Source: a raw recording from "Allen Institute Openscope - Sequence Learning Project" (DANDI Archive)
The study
Head-fixed mice on a running wheel passively watch three 2 s greyscale natural movie clips (A, B, C) while two-photon microscopy images several visual cortical areas and depths. It asks whether cortical neurons come to predict a learned sequence, and whether this is common to several areas.

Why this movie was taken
It is one of many recordings and was not chosen for what it shows. It comes from the random-order block (clips and grey screen) after 500 A-B-C repeats, with no earlier training session on record, 63 min into the session. Awake male mouse 683238 (100 days; Cux2-CreERT2;Camk2a-tTA;Ai93) expresses GCaMP6f in upper-layer excitatory neurons; it brightens when a cell fires. One plane in lateromedial visual cortex (LM), 271 µm deep. Left: fluorescence. Right: dF/F against each pixel's clip median, 0% (black) to +72% (white). Flickering speckle is noise. 142 frames, 0 to 59.32 s, about 0.42 s apart, each averaging 4 raw frames; motion-corrected, cropped, shrunk, smoothed. Pixels 1.21 µm. Stimuli change every 2 s (onsets 0.8, 2.8, 4.8 s and so on); A is already on at 0 s. Grey starts at 8.8, 12.8, 14.8, 24.8, 30.8, 36.8 and 38.8 s. Running speed is 0 throughout.

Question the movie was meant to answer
Which cells change in fluorescence, when, and does this relate to the clip or grey screen shown?

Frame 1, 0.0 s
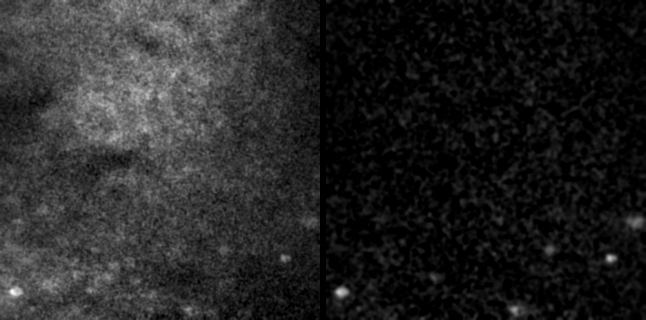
These neurons lie near the border of layers 2/3 and 4 in LM, a higher visual area that receives strong input from V1. At 271 µm, published depth schemes for mouse visual cortex disagree on which layer this is [PMC7092962, PMC10560757], and the Cux2 line labels excitatory cells in both [PMC5604087]. Here those cells carry GCaMP6f. When one spikes, voltage-gated channels admit calcium, the sensor brightens within tens of milliseconds, then fades over several hundred milliseconds, so each 0.42 s frame reports recent bursts better than single spikes. Thalamic, V1, local and feedback inputs converge on these cells, while inhibition usually keeps firing sparse. After 500 A-B-C repeats, the clips now come in random order with grey screens. This asks which cells follow a particular clip or its removal; prediction itself would need many trials and comparison with the ordered block.

At 0 s the mouse is stationary and clip A has been on for about 1.2 s. Only a handful of neurons are active: two compact, soma-sized spots stand well above their own clip medians, with three or four weaker ones, all in the same half of the field. Most of the network is quiet or below detection. The diffuse glow is probably neuropil plus out-of-focus fluorescence, and the dark patches are probably blood vessels or their shadows. One frame cannot show whether A drove these cells or they fired spontaneously.

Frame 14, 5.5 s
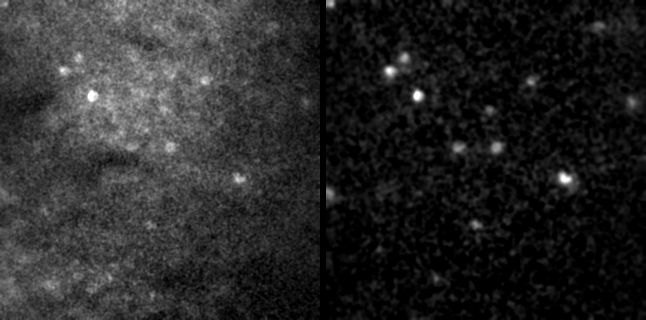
A new ensemble of LM neurons has become active together, probably driven by the clip A that started at 4.8 s. Just before that onset, at 4.6 s, only faint transients remained. Several cells are up by 5.0 s, and by 5.5 s, about 0.7 s into the clip, roughly ten soma-sized spots stand above their medians. They are scattered across the plane, mostly where cells were quiet at 0 s, while the cells bright then are now dim. Convergent V1 and local excitation could recruit cells sharing a preferred feature, with inhibition keeping the rest quiet.

The preceding clips, A then C, engaged fewer visible cells. A lower-edge cell that was weak at 0 s was strong from 1.3 to 2.5 s, during A, then faded during C. The brightest upper cell peaked at 2.1 s, 1.3 s into that A, stayed weak through C, and is bright again in this A. Two A presentations with C between them hint at a preference for A, but most of the present ensemble did not fire in the earlier A, and two trials cannot exclude chance. A single coactivation also fits a spontaneous or arousal-linked burst, but not running.

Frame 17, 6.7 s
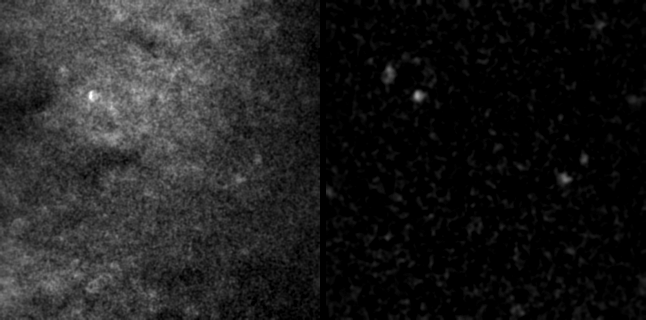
The LM ensemble is falling silent while clip A is still on, and its members do so at different times. Several weaker cells have nearly faded by 6.3 s, but the brightest upper cell and its left-hand neighbour stay strong until then, so they probably kept firing. Both drop at 6.7 s, while the bright right-hand cell declines more steadily. As the screen does not change until 6.8 s, this is not a response to clip offset.

Two other cells joined late: one near the right-hand cell is faint at 5.9 s, clearer at 6.3 s and fading at 6.7 s, and a weaker one lies between it and the centre. Staggered timing suggests that cells follow features at different moments in the clip, with adaptation and local inhibition probably ending their firing. The diffuse signal drops between 5.9 and 6.3 s, before the two leaders fade. The fine texture of the resting tissue stays the same, so this fits quieter neuropil better than a focus shift. One presentation cannot separate clip-locked timing from a spontaneous burst dying away.

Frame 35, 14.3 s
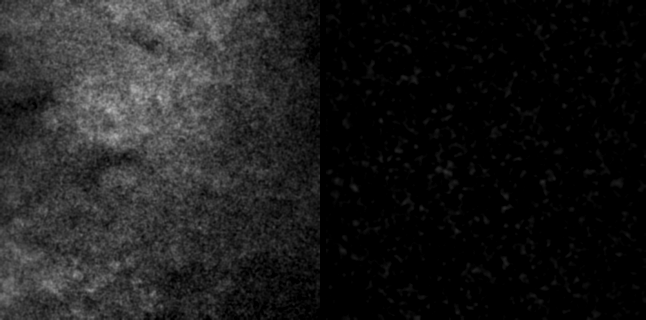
LM fires sparsely through this stretch, then falls to a very quiet state, and grey screen alone explains neither. Cells take brief turns: two upper cells flash at 7.6 s and a lower cell at 8.0 s, during clip C, and a cell near the lower edge appears at 8.8 s, as the screen turns grey. The strongest event comes within grey. An upper-left cell is silent at 9.3 s and at the top of the dF/F scale by 9.7 s, 0.9 s into grey, and stays there at 10.1 s. The lower cell fires again and peaks at 10.1 s, and a second upper-left cell follows at 10.5 s; neither upper-left cell belongs to the pair seen at 6.7 s. These bursts begin after C has ended, so they are not leftover clip signal. They are probably spontaneous or feedback-driven, though a delayed response to clip removal is possible.

A right-hand cell is already active at 10.9 s, 0.1 s into clip A, perhaps too early to be purely visual, and strengthens to 11.8 s, so A may have reinforced firing that had begun. It is gone by 12.6 s, just before the next grey, so losing the clip did not start the silence that lasts to 14.3 s. The diffuse signal also sinks without a change in tissue texture, fitting quieter neuropil and perhaps lower arousal.

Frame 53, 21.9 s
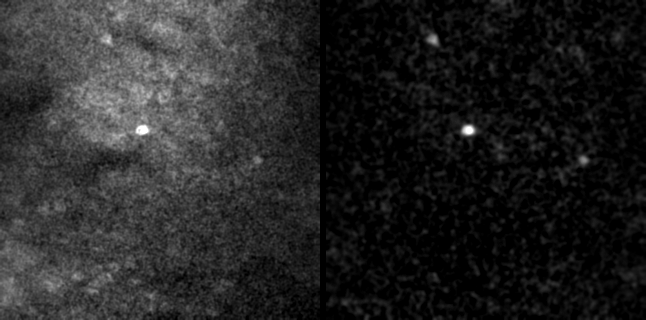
LM stays nearly silent through the rest of the grey and even after clips resume with C at 16.8 s, then different small groups of cells fire in turn. One cell at the edge of the field brightens briefly at 16.0 s, still in grey, and at 17.7 to 18.1 s, about 1 s into C, only weak transients show, mostly near the edges. Returning visual input is therefore not enough to re-engage these cells: low arousal, or a clip that few of them prefer, could keep them quiet.

During clip B a lower cell fires at 20.2 s, 1.4 s after onset. The same cell was strong around 2 s during an A presentation, so it does not answer one clip alone. Two neighbouring left-side cells follow at 20.6 s. By 21.9 s, 1.1 s into A, all three have faded, which fits GCaMP6f decay after brief firing. One central cell is now at or above the top of the dF/F scale, probably from a burst of several spikes, with two weaker cells far from it. Strong convergent input probably drove that burst while inhibition kept most neighbours quiet, but its link to the clip needs repeats.

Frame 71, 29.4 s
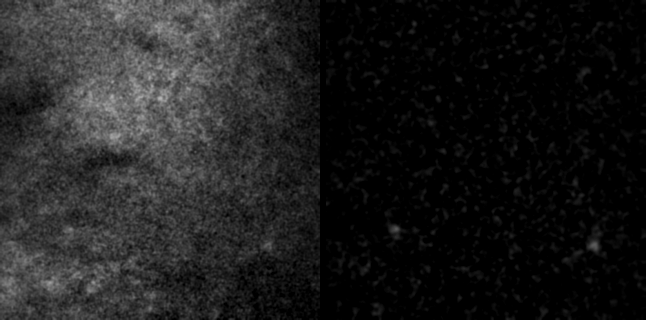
LM keeps firing through small, changing groups of cells, and one cell bursts in both grey and a clip, so its activity does not simply follow clip onset. The central burst has decayed by 23.1 s, when a cell at the lower edge is strong, 0.3 s into C; a top cell replaces it at 23.6 s. A lower-left cell then bursts at 25.2 s, 0.4 s into grey, and is fading by 25.7 s, with weaker cells near the top. Clip removal, feedback or spontaneous firing could drive it.

An upper cell fires strongly at 26.5 s, 1.7 s into grey, and is still very bright at 26.9 s, so its burst began before clip B appeared at 26.8 s. A lower cell joins at 26.9 s; it also fired in grey at 10.1 s. The lower-left cell, silent by 26.1 s, bursts again at 27.3 to 27.8 s, 0.5 to 1 s into B, and then decays over about 1.5 s. By 29.4 s, 0.6 s into C, it has nearly gone and only a weak right-hand cell joins it, so a new clip alone does not reliably recruit a large ensemble.

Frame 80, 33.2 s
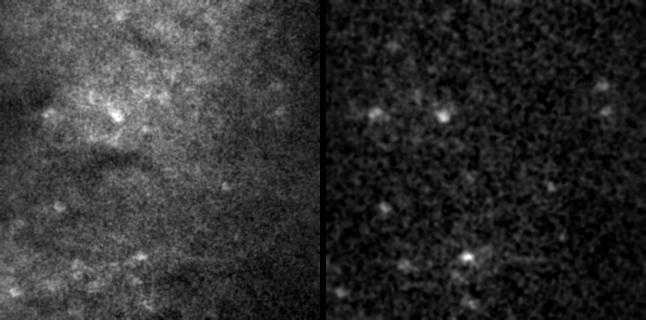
A new group of LM neurons joins activity that began during grey, and the timing suggests that the clip A starting at 32.8 s recruited them. Two upper-left cells, a left-hand cell, two cells near the right edge and some weaker lower ones appear by 33.2 s, within about 0.4 s of onset. That is ample time for V1 input to reach LM and for GCaMP6f to brighten. The diffuse signal jumps across the whole field with them. The tissue texture and position do not change, so this fits a widespread rise in neuropil activity better than focus change or brain motion.

Not every active cell answers the clip. A lower-left cell is strong at 30.7 s, then nearly gone 0.3 s into grey, so its firing probably ended with the preceding clip. By 32.0 s, still in grey, a top cell, an upper-left cell and a lower cell are active. The lower cell stays bright into the clip while the top one fades, so the lower cell probably kept firing across the boundary, through feedback or spontaneous drive. A spontaneous or arousal-linked burst could also explain the wider recruitment.

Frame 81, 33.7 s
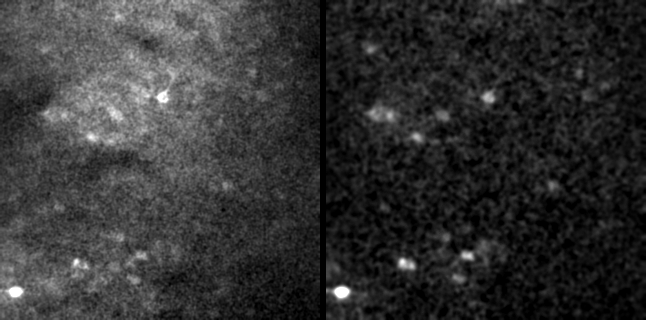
The LM ensemble is turning over within a single clip: about 0.9 s after the onset of A, the neurons that led at 33.2 s are fading as others take over. A cell at the lower-left edge rises from weak to at or above the top of the dF/F scale, probably through a burst of several spikes. Two adjoining lower cells and an upper-central cell also brighten, the latter with a thin process visible, probably a dendrite. Meanwhile, the left-hand cell and right-edge pair nearly disappear, and the brightest upper-left cell dims, as expected if they fired briefly and calcium was then cleared.

The lower cell active since grey persists, though dimmer. Cells may be following successive clip features, with inhibition and adaptation curbing the earlier responders. A spreading spontaneous burst remains possible. The tissue stays in place and keeps its texture, so brain motion does not explain these opposite changes across the plane.

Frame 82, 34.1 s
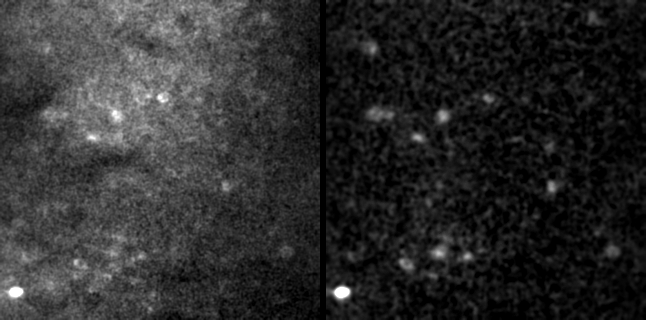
LM keeps handing activity from neuron to neuron 1.3 s into clip A, with no screen change to explain it. The upper-central cell and two lower cells that were bright at 33.7 s have dimmed, which fits calcium clearance and GCaMP6f decay after their firing slowed or stopped. Meanwhile the brightest upper-left cell of 33.2 s, which had dimmed at 33.7 s, brightens again, so it probably fired a second burst rather than simply dropping out. A lower cell between the two fading ones appears, and a right-hand cell brightens modestly. Another emerges weakly near the lower right edge.

Other cells hold on: the left-hand group dims only slightly, and the lower-left edge cell stays at or above the top of the scale. It may still be firing, or a large burst may be decaying out of view above that limit. Turnover with some re-entry fits cells tuned to different or repeated moments of the clip, but only repeats could separate that from spontaneous sequential firing.

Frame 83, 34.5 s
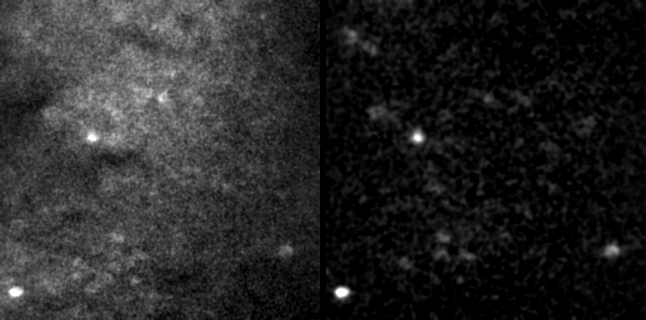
LM activity is narrowing from a distributed ensemble to a few strongly active neurons, about 1.7 s into clip A and still before it ends. One cell left of centre, moderate at 34.1 s, now reaches the top of the dF/F scale, so it probably fired a fresh burst. The lower right-edge cell also strengthens. Meanwhile, a similarly bright cell about 40 µm from the first nearly vanishes, the right-hand cell drops out, and the left-hand group and lower cells fade.

These opposite changes in close neighbours fit cells with different inputs, and argue against a shared rise in excitation. Adaptation and inhibition probably silence the losers, with GCaMP6f decay following. The texture of the resting tissue stays normal, so a focus shift is unlikely to have produced the fading.

The lower-left edge cell has stayed at the ceiling for about 0.8 s, which makes continued firing more likely, though a very large burst still decaying above the scale remains possible.

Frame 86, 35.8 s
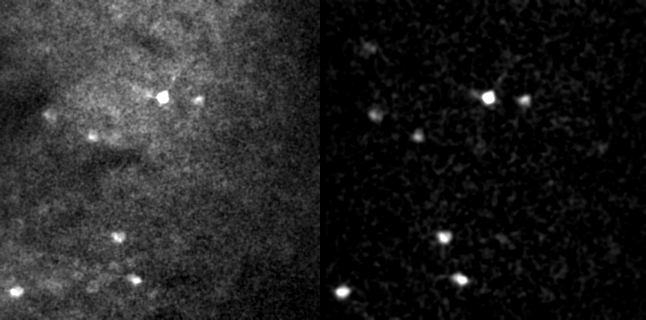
LM recruits another ensemble after clip A is shown again at 34.8 s, and its members again peak at different times. Around onset, at 34.9 s, the left-of-centre cell is decaying and the lower right-edge cell fading, while two upper-central neighbours are only weakly active. By 35.3 s a left-hand cell and two lower cells have brightened sharply, consistent with convergent visual drive. The left-hand cell then fades, as after a brief burst, while the lower pair stays bright.

At 35.8 s, 1 s into the clip, one of the upper-central neighbours jumps to the top of the dF/F scale, with thin processes extending from its soma. It probably fired several spikes, and backpropagating spikes could raise calcium in those dendrites too. Later clip features or recurrent excitation could explain the delay.

The lower-left edge cell dims at 34.9 s, then recovers, which suggests separate bursts. This A came directly after another A, and a few cells took part in both, but the lower pair was at most weakly active in the first. The clip alone therefore does not fix which cells fire; adaptation, internal state or spontaneous coactivation must matter too.

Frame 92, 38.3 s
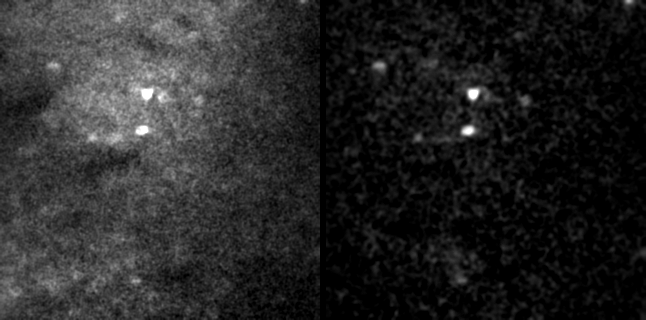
LM stays active as grey begins at 36.8 s, quiets over the following second, and then two close neighbours fire strongly with no screen change to trigger them. The upper-central cell decays from 36.2 s, as if its burst ended mid-clip and calcium was then cleared. The lower pair also fades gradually. The lower-left edge cell stays strong until about 37.0 s, then nearly disappears by 37.9 s, so its firing probably lost support when the clip ended.

The cell just right of the upper-central one and the left-of-centre cell dip and then peak at 37.0 s. The left-of-centre cell was already rising at 36.6 s, so clip removal did not start its recovery; both then fade.

At 38.3 s, 1.5 s into grey, two somata just left of the upper-central cell leap to the top of the scale from near silence. Shared local excitation or feedback could synchronise them, as could a delayed response to clip removal or expectation of a clip. The diffuse signal also rises modestly, fitting renewed neuropil activity.

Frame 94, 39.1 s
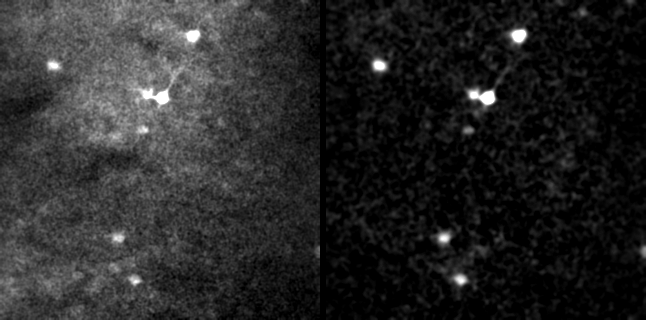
LM builds a larger ensemble without a clip: grey continues through 38.8 s, so this recruitment is probably internally generated. By 38.7 s the upper-central cell joins the first two somata, and an upper-left cell jumps from weak to strong. A top cell and two lower cells are only faint then, but stand out by 39.1 s, the top cell reaching the ceiling. All were already visible around or before the 38.8 s boundary, so a missing clip is unlikely to have started the event, although expectation could still contribute.

The leaders hand over as others join. The lower of the first two somata is nearly gone by 39.1 s, and its partner dims slightly, so they fired together but not for equally long. A process from the upper-central soma, probably a dendrite, brightens too, as backpropagating spikes would produce. Recurrent excitation, feedback or raised arousal could spread this activity, with inhibition and adaptation ending early responses; running is ruled out.

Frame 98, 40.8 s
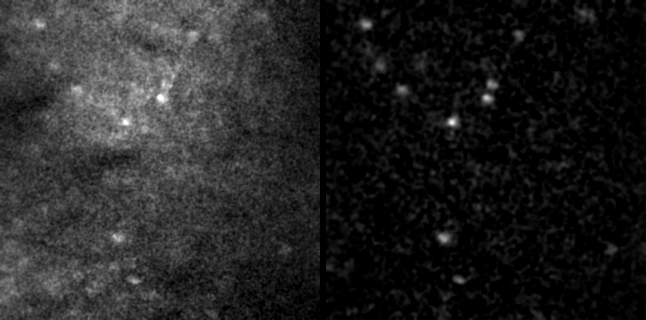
The LM ensemble winds down over the second grey period, while a few neurons still fire in sequence without a clip. The top, upper-left and upper-central cells fade gradually from 39.1 to 40.8 s, as if their bursts ended and calcium was then cleared. The upper-central cell takes longest to drop from the ceiling, consistent with a larger or longer burst, and its left-hand partner is nearly gone by 40.0 s.

Other cells join late. A corner cell at upper left is faint at 39.5 s and strong by 40.0 s, and the lowest cell dims, then rebrightens at 40.0 s, suggesting a second burst. A spot just above the upper-central soma grows until 40.4 s while that soma fades, so it is probably a neighbouring neuron rather than its dendrite. Recurrent or feedback input could sustain this relay.

Two left-side cells appear at 40.8 s, right at clip onset. That is probably too early for visual drive, though frame averaging blurs the boundary; spontaneous firing or expectation remains possible.

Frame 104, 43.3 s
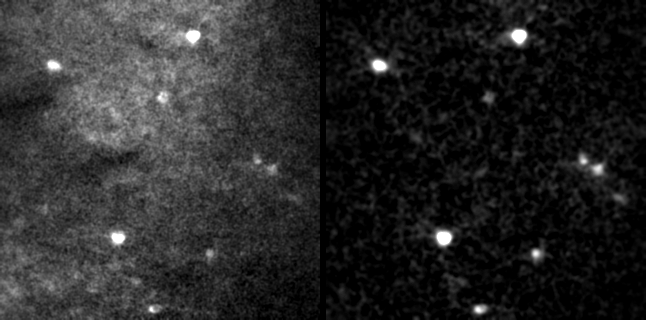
LM nearly falls silent during the clip C that began at 40.8 s, then produces a strong synchronous response just after clip A starts at 42.8 s. The two left-side cells fade sharply by 41.2 s, as after brief firing, which gives no support for sustained drive from C. At 41.7 s the persistent lower cell rebrightens and two right-hand cells join briefly; by 42.5 s almost nothing stands out. The tissue texture is unchanged, so weak drive and inhibition are likelier than a focus shift.

The lower cell and one to its right are back by 42.9 s, perhaps too early to be purely visual. By 43.3 s, 0.5 s into A, the top, upper-left and lower cells reach the dF/F ceiling, probably through bursts, as a right-hand pair and a lower-edge cell appear. This fits clip-driven recruitment, as after the A onsets at 4.8, 32.8 and 34.8 s. However, the cells are mostly different ones each time, and the top and upper-left cells occupy sites active during the preceding grey, so shared excitation or arousal could also re-engage them.

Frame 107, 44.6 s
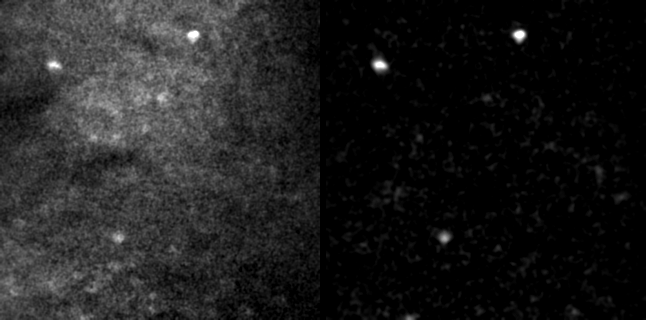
LM is letting go of the ensemble that appeared early in clip A, and its members fade at very different rates before the clip ends at 44.8 s. The right-hand pair, the weaker lower cell and the lower-edge cell dim from 43.8 s and are nearly gone by 44.2 to 44.6 s, as after brief firing and calcium clearance. The brightest lower cell holds its level until 43.8 s and then declines, so its firing probably continued a little after 43.3 s before ending. The top and upper-left cells stay at or near the ceiling through 44.6 s, so these two probably fired longer.

Few cells take over: an upper-central cell peaks at 43.8 s, and some weak ones, including one at the lower edge, appear briefly by 44.2 s. Unlike the A that began at 32.8 s, this presentation shows little handover. The clip is the same, so its later features cannot be the whole explanation; network state or adaptation probably shapes how far activity passes on. The diffuse signal also falls, and unchanged tissue texture makes quieter neuropil the likelier cause.

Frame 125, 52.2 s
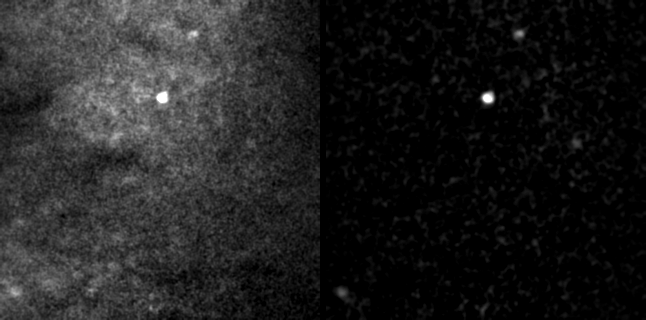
LM passes through a late-clip burst, a near silence and a new burst over four consecutive clips, B, C, A and A. The top and upper-left cells have nearly faded by 45.9 s, as expected once firing stops and calcium is cleared. The lower cell, faint at 45.4 s, returns and reaches the top of the scale at 46.3 s, 1.5 s into B, together with the upper-central cell, a right-hand cell and several weaker ones. Later features of B or recurrent excitation could recruit them. At 47.1 s, 0.3 s into C, these cells are already fading, so they are not answering C.

A right-edge pair does appear around the start of C, and by 47.5 to 48.0 s the upper-left cell is back at the ceiling with a lower-left one joining, which fits recruitment by C. Both have faded greatly by 48.8 s, and LM is almost silent from 49.2 to 50.5 s, during the first A. In the second A the upper-central cell is back at 50.9 s, perhaps too early to be visual. It and the top cell are at the ceiling by 51.3 s, 0.5 s after onset, and the top cell fades while the upper-central one stays there to 52.2 s. The same clip shown twice running gives silence and then bursts, so internal state must gate the response.

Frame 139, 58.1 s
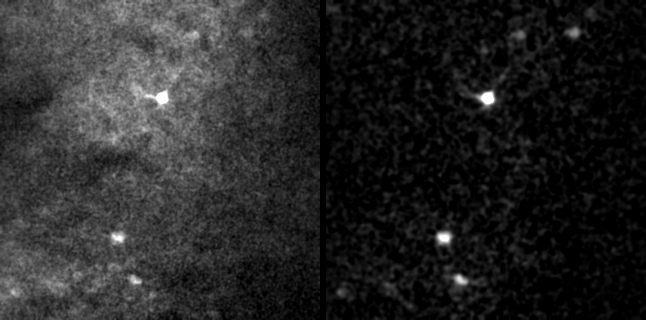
LM cycles from sparse firing through near silence to a strong burst while clips B, A and B run, and the two B presentations end alike. The upper-central cell dims from 52.2 to 54.3 s, partly recovers at 54.7 s, probably by firing again, and is gone by 56.8 s. A lower-edge cell is rising by 52.6 s and strong at 53.0 s, only 0.2 s into B, so its firing began before the clip. Activity then passes along in turn: a left-hand cell peaks at 53.4 s, the lower-left edge cell at 53.9 to 54.3 s, and two lower cells at 54.3 to 54.7 s.

During A almost nothing is recruited, and LM is nearly silent from 56.0 to 57.6 s. By 58.1 s, 1.3 s into the next B, the upper-central cell is at the ceiling with thin processes, probably dendrites invaded by backpropagating spikes, and the two lower cells return with it. The same trio was active 1.5 s into B at 46.3 s, though one lower cell was weak then, and 1.5 to 1.9 s into B at 54.3 to 54.7 s. A late feature of B could recruit them, but the B clips at 18.8 and 26.8 s did not, and the trio also fired together during A at 35.8 s and in grey at 39.1 s, so recurrent coupling or state must contribute. The diffuse signal falls and rebounds with unchanged tissue texture, fitting neuropil activity or arousal.

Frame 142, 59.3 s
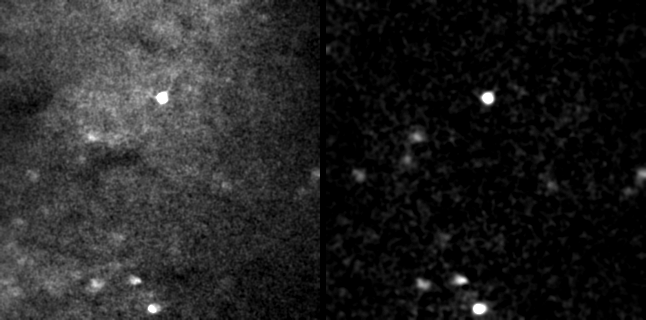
LM passes activity to a new group of neurons around the change from B to C at 58.8 s, while one cell stays strongly active across it. The two lower cells that returned together part ways: the upper one fades from 58.1 s, while the other jumps to the ceiling at 58.5 s and dims only by 59.3 s, so shared recruitment did not mean equal firing. The upper-central soma remains at the ceiling, but its processes, still visible at 58.9 s, fade by 59.3 s. Thin dendrites clear calcium quickly, so its firing may have slowed.

A left-hand cell and weak spots near the right edge are visible at 58.9 s, perhaps too early for visual drive. By 59.3 s, 0.5 s into C, a lower-edge cell reaches the ceiling and several left-side cells join, which fits visual recruitment. That lower-edge cell was also strong at 23.1, 43.3 and 53.0 s, each within about 0.5 s of a clip onset, in C, A and B respectively. It may respond to clip onset in general rather than to one clip, although at 53.0 s it had started rising before the change. Testing that needs many trials, since comparable bursts arose during grey.

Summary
LM upper-layer excitatory neurons combine V1, thalamic, feedback and local input, and inhibition usually keeps their firing sparse. GCaMP6f reports their recent bursts. Over 59 s in a stationary mouse, small, changing groups of cells took turns against a mostly quiet network.

About ten cells were active at 5.5 s, during clip A. The plane fell nearly silent from 12.6 to 15.6 s, beginning just before grey, and stayed sparse after clips resumed. A richer period followed: from 33.2 to 34.5 s activity passed between cells within one A, and a partly different ensemble formed at 35.3 to 35.8 s in a second A. During grey, a further ensemble grew at 38.3 to 39.1 s and wound down by 40.8 s. Several cells burst at 43.3 s, early in A, and others at 46.3 s, late in B. Firing then alternated between near silence (49.2 to 50.5 and 56.0 to 57.6 s) and renewed bursts (51.3, 53.0 to 54.7 and 58.1 to 59.3 s). Visual drive probably shaped some of this, with recurrent excitation, feedback or arousal supplying the rest. Running did not. The diffuse signal rose and fell with the number of active cells while tissue position and texture held steady, so neuropil activity explains it better than focus.

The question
The movie answers this partly. It shows clearly which cells change and when, and the order of clips gives a hint of clip dependence. The strongest early responses, 0.3 to 1 s after onset, followed A at 4.8, 32.8, 34.8 and 42.8 s, and A drew on average about three times as many early rises as grey or C, and more still than B. But A at 20.8 and 48.8 s drew no early rises, grey at 38.8 s had as many as a strong A, and the cells largely differed between A trials. Across all presentations, activity patterns were not reliably more alike for the same clip than for different ones. The A tendency was noticed after looking; a recording of LM in this mouse the next day showed it too, but one a week later did not. Neither clip presence nor grey alone sets activity, and the movie does not test sequence prediction.

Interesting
1. Three cells, the upper-central one and two lower ones, were active together 1.3 to 1.9 s into each of the last three B clips (46.3, 54.3 to 54.7 and 58.1 s), though one was weak at 46.3 s. They did not fire in the first two B clips, and they were also coactive in A at 35.8 s and in grey at 39.1 s. They may be a coupled group that a late feature of B can engage. Confidence is low to moderate. Test across all B trials, against shuffled data and with pupil size accounted for.

2. One lower-edge cell was strong at 23.1, 43.3, 53.0 and 59.3 s, each within about 0.5 s of the onset of a clip, but in C, A, B and C. It could signal clip onset in general, or this could be chance. Confidence is low. Align all its trials to clip identity, grey and onset.

3. Close neighbours diverged: of two cells about 40 µm apart, one brightened as the other vanished (34.5 s), and the pair that fired together at 38.3 s separated by 39.1 s. The top and upper-left cells also fired together at 39.1 and 43.3 s but apart at 48.0 and 51.3 s. Cells may share some input but differ in tuning, adaptation or inhibition. I am fairly sure of the divergence, less of its cause. Test with faster imaging, neuropil correction, and noise correlations against distance and tuning.

